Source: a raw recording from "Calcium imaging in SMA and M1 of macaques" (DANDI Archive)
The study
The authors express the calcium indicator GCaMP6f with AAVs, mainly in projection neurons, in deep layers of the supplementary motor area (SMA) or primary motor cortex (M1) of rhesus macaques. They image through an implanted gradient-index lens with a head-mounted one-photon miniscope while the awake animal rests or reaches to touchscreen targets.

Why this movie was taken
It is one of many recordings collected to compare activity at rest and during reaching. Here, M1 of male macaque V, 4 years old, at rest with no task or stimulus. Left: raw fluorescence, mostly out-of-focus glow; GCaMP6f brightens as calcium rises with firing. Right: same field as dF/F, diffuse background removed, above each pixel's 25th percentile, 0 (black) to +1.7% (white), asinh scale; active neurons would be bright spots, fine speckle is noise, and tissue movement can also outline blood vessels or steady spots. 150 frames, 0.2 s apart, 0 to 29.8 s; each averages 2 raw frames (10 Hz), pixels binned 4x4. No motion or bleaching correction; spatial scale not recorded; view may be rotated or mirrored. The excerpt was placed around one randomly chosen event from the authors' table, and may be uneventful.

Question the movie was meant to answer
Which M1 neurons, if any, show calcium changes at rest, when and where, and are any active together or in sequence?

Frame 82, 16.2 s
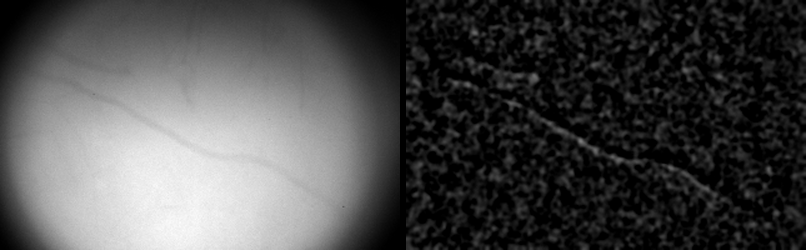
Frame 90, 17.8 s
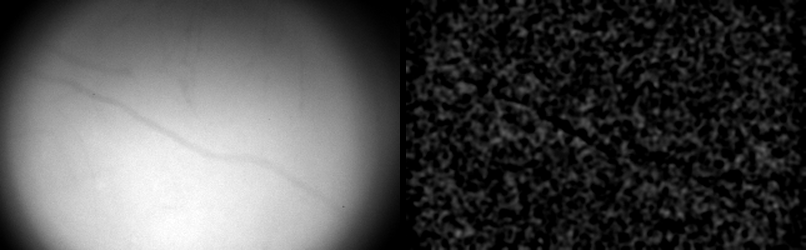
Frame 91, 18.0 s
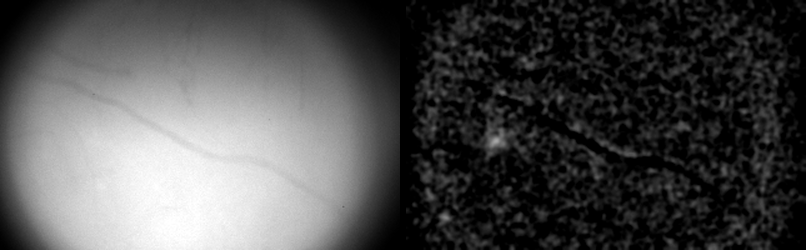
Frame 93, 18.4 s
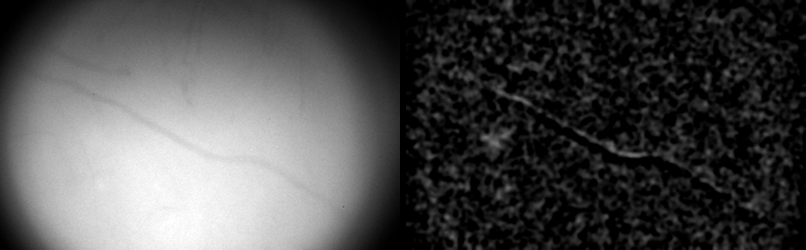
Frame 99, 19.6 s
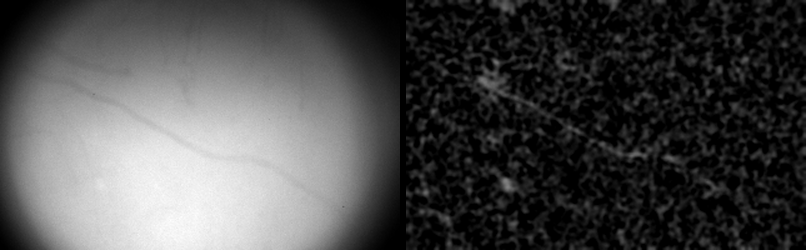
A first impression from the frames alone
A whole-field calcium-like flash, a single-cell burst and a tissue reversal coincide in an animal at rest. Seen: the raw glow rises from 17.8 s by roughly 2-3% (earlier notes), peaks at 18.0-18.2 s and falls by about 18.6 s. The cell below the vessel appears in the same step. The long vessel's bright edge is below its dark band at 16-17 s and above it at 18.4 s. It then stays mainly on that new side to the end, so the flash falls on a reversal in tissue position, not just one more pulse. Earlier side changes, near 6 and 10 s, brought no such cell. Inference: a small unrecorded body movement or arousal event may have recruited the local network and shifted the brain together. An optical effect of the shift could explain the glow, but it explains the compact cell poorly.

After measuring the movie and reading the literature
Resting motor-cortex calcium flash arrives as tissue shifts
Once in a 30-second resting clip, a patch of monkey motor cortex brightened by about 2% while one cell flared and the tissue moved by less than a pixel; a small unrecorded movement or arousal event is the likeliest reason, but that was not measured.

What cannot be tested comes first. No video, muscle record, reach times or calcium-insensitive channel exists, so the cause of this event is open. Image sharpness also rose at the flash, in the 97th to 99th percentile of the clip, so a brief focus change cannot be excluded.

The coincidence itself is real, once in one excerpt. Around 18 s the whole field brightens by about 2%, one compact cell below the long vessel brightens in the same step, and the tissue shifts by about 0.7 display pixels. The cell is not produced by lateral motion: its step is about eight times the spread at random sites, and it reads zero at 20 other frames with the same displacement. The reader's details need two corrections. The glow returns to baseline near 19.4 s and then undershoots. The tissue drifts back to the middle at 21-24 s instead of keeping its new side, and its return began before the flash.

Lateral displacement alone does not make the glow. Two earlier reversals of similar size gave no comparable flash, and level and position are uncorrelated in this clip. The glow is nearly uniform but strongest around the active cell. Two other spots follow 0.6-0.8 s later; another fires at 23.6 s without flash or shift.

The other movies support the link only in part. Flashes occur in all three movies of this animal. Across its eight flashes displacement is larger than at shifted times (0.47 against 0.28 px, p=0.0008; 0.43 against 0.28, p=0.003, without this event). But six come from one task movie with a regular rhythm, only two of eight shifts are individually exceptional, and the other resting flash has none. Only this flash shows the contrast rise. In monkey Q, 13 global rises show no association, and monkey U has no flash. I therefore claim no more than monkey V.

The best reading, at about 55%, is a small movement or arousal change that engaged local neurons and moved the brain. Axial motion (20%) and chance overlap with slow drift (15%) remain serious rivals. Blood absorption could explain the later trough, but vessel contrast did not settle it.

The source paper says its spontaneous state included occasional movements and reports coactive cells and sequences; the passages read do not describe such a flash, and processing suppresses glow and shift. The nearest opened paper, PMC10592480, shows broad neuronal transients with twitches in resting mice. Here the new part is a single macaque example. Its practical use is a caution: synchrony at rest in such recordings may carry unmeasured movement.

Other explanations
1. Optical or z-motion artefact. For: nearly uniform glow (1.7-2.1% over a two-fold brightness range) and, at this flash, a contrast rise larger in fine than coarse detail, as refocusing would give. Against: the other 7 V flashes have no such contrast rise; lateral reversals of similar size give no flash; level does not follow dy (r=-0.08); shifts at flashes have both signs. z was not measured. About 20% for the glow; about 5% for cell A, which is at zero in displacement-matched frames.
2. Chance overlap of a spontaneous network event with slow drift. For: drift began at frame 82; only 1 of 2 resting flashes has a large shift; excerpt holds one event. Against: pooled V test. About 15%.
3. Mainly haemodynamic. For: trough about 2.4 s later. Against: bright phase rises within 0.6-0.8 s with a focal cell. Vessel contrast inconclusive. About 6%.
4. Light or gain fluctuation. For: near-uniform glow. Against: hot spot, contrast change, slow decay with undershoot. About 4%.

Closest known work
Nearest: PMC10592480 (opened, passages): wide-field mouse cortex; startle or twitch events give transient broad neuronal activation and haemodynamics follow neural events. Same in kind; there behaviour was filmed, here it was not. What is left as new: only a single resting instance in macaque deep M1 through a lens, with cause untested.
PMC12192352 (opened, passages): same data; coactivation and sequences, no flash or displacement.
PMC8211867 (opened, passages): macaque motor cortex two-photon; movement-modulated calcium, and tissue stabilisation essential once arm movement was introduced; reaching, not rest.
PMC4956408 (opened, passages): macaque V1 wide-field GCaMP6f; acquisition locked to heartbeat; visual.
PMC8382832 (opened, passages): macaque V1 lens miniscope with motion correction; nothing on movement-linked flashes in passages seen.
PMC5069299 (search abstract only): largest monkey motor-cortex spiking component reflects movement timing, not type.

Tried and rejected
Gamma 1.3 decoding, rejected by the shot-noise test; displacement, contrast and matched-position tests were rerun with the correct gamma. Vessel contrast as dilation readout: inconsistent across V's three movies. Global level against dy: r=-0.08, -0.37, -0.03 in V's three movies. Spot C: clear only at frame 117, next to the moving vessel edge, not counted. Lead-lag: no order resolved. Frame-to-frame alternation (perhaps pulse, not verified) was removed by 1-2-1 smoothing.
Excerpting and processing: the clip was placed around one event from the authors' table, so event frequency cannot be estimated and cell activity was selected for. Two-frame averaging limits timing to about 0.2 s. The right panel's percentile baseline and band-pass turn sub-pixel shifts into bright vessel edges and create the bright rim at the flash; measurements used the left panel instead. 8-bit display and enlargement cannot create a 2% field rise; whether unseen axial motion within the raw data did is not excluded.

